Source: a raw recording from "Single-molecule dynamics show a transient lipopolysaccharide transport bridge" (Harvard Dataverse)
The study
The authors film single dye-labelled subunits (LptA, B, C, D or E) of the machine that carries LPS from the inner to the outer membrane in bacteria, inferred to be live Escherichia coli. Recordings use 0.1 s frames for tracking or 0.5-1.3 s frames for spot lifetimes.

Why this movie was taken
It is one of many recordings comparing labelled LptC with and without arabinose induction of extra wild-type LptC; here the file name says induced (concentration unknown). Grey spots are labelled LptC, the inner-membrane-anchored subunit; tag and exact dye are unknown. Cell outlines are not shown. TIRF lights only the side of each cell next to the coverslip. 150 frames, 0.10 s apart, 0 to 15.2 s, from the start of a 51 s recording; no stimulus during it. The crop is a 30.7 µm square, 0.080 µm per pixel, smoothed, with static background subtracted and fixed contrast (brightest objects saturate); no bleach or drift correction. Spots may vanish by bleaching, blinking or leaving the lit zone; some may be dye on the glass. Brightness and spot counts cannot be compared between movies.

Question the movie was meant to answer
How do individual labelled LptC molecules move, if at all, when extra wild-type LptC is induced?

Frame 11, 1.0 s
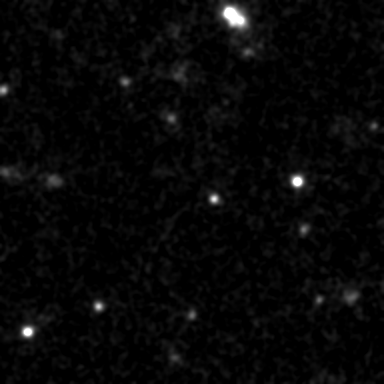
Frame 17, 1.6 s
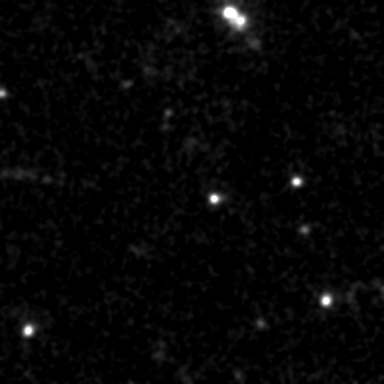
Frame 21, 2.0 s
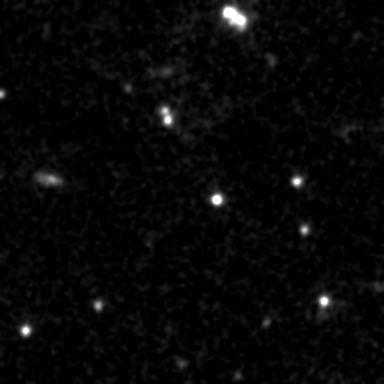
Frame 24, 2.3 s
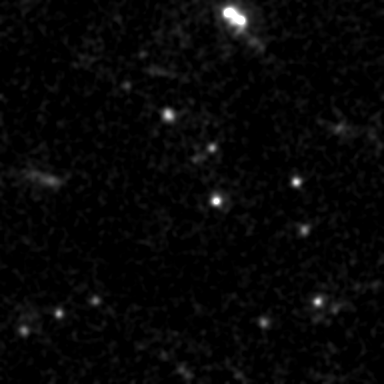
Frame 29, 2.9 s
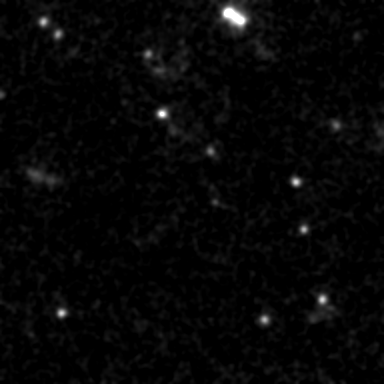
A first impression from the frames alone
LptC reappears at one site for 14 s without its position spreading. Seen: a compact copy is at this site at about 1.0-2.6, 6.0-8.2, 10.8-12.1 and 13.0-15.2 s, with dark gaps of seconds. Its positions in these bursts fall within about 0.5 µm of each other, no wider than the 0.15-0.35 µm wander typical within 1.5 s. Inference: an unconfined slow diffuser would spread roughly threefold more over ten times the time, so the wander seems to plateau. That suits one blinking LptC held in a corral, or a stable site (perhaps LptB2FG in a bridge) that successive copies occupy. The notes recorded recurrence but not this lack of spreading, which argues against plain slow diffusion.

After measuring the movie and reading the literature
LptC roams one patch without spreading
At one site in one movie, a labelled transport protein keeps vanishing and reappearing within a patch about 0.7 micrometres wide for 14 seconds, which ordinary wandering over a small curved cell surface, lit only near the glass, could explain without any special trap.

LptC is anchored in the inner membrane, so a copy not locked into a bridge should wander over the cell. The first reader saw one spot that vanishes and returns for 14 s without spreading, and suggested a corral or a stable transport site. The key missing test comes first: this movie has no outlines, so the shape of the cell under the spot is unknown.

The observation holds, for one site in one movie. Eighty-eight localisations in five runs fall within 0.78 x 0.70 um. Squared displacement climbs for about half a second, then stays near 0.11-0.15 um2 out to 14.5 s, across the dark gaps, while fixed spots stay below 0.01. Unconfined planar diffusion with the measured steps almost never stays this compact (0 of 1000). The molecule also moves too much for an immobile bridge.

The reader missed that the spot dims from the centre of its patch to the rim, by about half, even without the bright frames. Several times it fades or emerges gradually at the lower rim. That suits a molecule moving up the side of a rounded membrane, away from the light. A flat corral with realistic localisation error does not reproduce the dimming (0 of 1000). Free diffusion on a 0.4 um sphere or an upright cell reproduces most of the measurements, although its long-lag spread is slightly too large at the first settings tried.

Several results limit this reading. Four of 13 on/off crossings are abrupt, so blinking or bleaching also acts. The dimming is no stronger at flat sites than elsewhere, and some fixed spots show it too (7 of 24 flat, 15 of 66 spreading, 6 of 32 fixed). Flat tracks are not concentrated at poles.

The apparent repeat also fails. In six movies 24 of 91 mobile tracks look flat, but simulated free diffusion on an ordinary rod passes the same criterion in 9-35% of tracks. On such a rod, 5-20% of tracks stay as compact as this site at long lags. For a site picked because it recurs, that is not rare enough to demand a trap.

The likeliest account, about 70%, is ordinary diffusion on a curved cell seen through projection and a shallow light field, with a small rounded surface favoured over a lying rod. This is inferred. A true membrane domain remains possible, about 10%. Sub-micrometre confinement of E. coli membrane proteins over seconds is already published for TonB and FepA (PMC5147803), and boundary effects on apparent diffusion are known (PMC9374337). The source paper could not be opened. A cell outline at this site, or 3D tracking, would decide.

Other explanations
1. Flat in-plane corral (R about 0.37 um) with blinking, about 15%. FOR: fits MSD and SDs; abrupt crossings. AGAINST: predicts rho near 0 (0/1000 reach -0.57 even with localisation error) and edge brightness near 1 against 0.44. Caveat: 6 of 32 fixed spots also reach rho <= -0.4 for other reasons.
2. A pole-specific trap, about 5%. FOR: a few flat tracks lie at cell tips. AGAINST: 23% of flat tracks lie within 0.5 um of a skeleton end, against 28% of spreading tracks and 27% of random cell points (n=13 and 29, crude outlines in crowded cells).
3. Successive or overlapping molecules; compatible with all of these. FOR: two blobs in f80; two fits in f149. AGAINST as the sole cause of dimming: rho -0.64 with A<230 and -0.44 with A<200.
4. Immobile bridge site, about 3%. AGAINST: wander about 5 times that of fixed spots.
5. Plain slow unconfined planar diffusion, about 5%. AGAINST: the D small enough to fit the spread has steps far too small.
6. Drift, dye on glass or noise, <2%.

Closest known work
PMC5147803 (opened), nearest: TonB (inner membrane) and FepA (outer membrane) tracked singly in live E. coli; MSD plateaus, radii 0.27 and 0.18 um, unchanged over 10 s, with projection of the curved cell modelled. Same: sub-micrometre confinement of an inner-membrane protein for seconds. Left as new: only that one LptC site does it across dark gaps, in a larger patch (about 0.37 um radius), with centre-to-rim dimming.
PMC9374337 (opened, passages): the cell boundary alone makes diffusion look confined. Same caution; cytoplasmic proteins, milliseconds.
PMC3485324 (abstract only): TetA diffusion in the E. coli inner membrane depends on length scale; FRAP/FCS, not tracks.
PMC10842706 (source): could not be opened.

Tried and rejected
Drift and repeated frames: none. Global illumination flicker: correlation 0.19 with global signal, 0.22 and -0.16 with fixed spots, 0.3 with a neighbouring cell. Pole enrichment: none. Automatic tracker, which dropped bright and faint frames: rho +0.10; -0.67 from the common centre, so the first value reflects a biased centre. Flat MSD as a repeat across movies: rejected, because free diffusion on a rod passes equally often. Rim dimming as a mark of flat sites: rejected. First-draft claim that a lying rod lets the molecule escape: weakened, since 5-20% of simulated tracks stay as compact.
Could processing have made it? Smoothing and static background subtraction act alike on fixed spots, which do not wander; saturation affects the brightest frames only, and the dimming survives without them. Projection of a curved surface could create the apparent confinement, and is the preferred explanation. The 15 s excerpt limits what can be said about permanence.

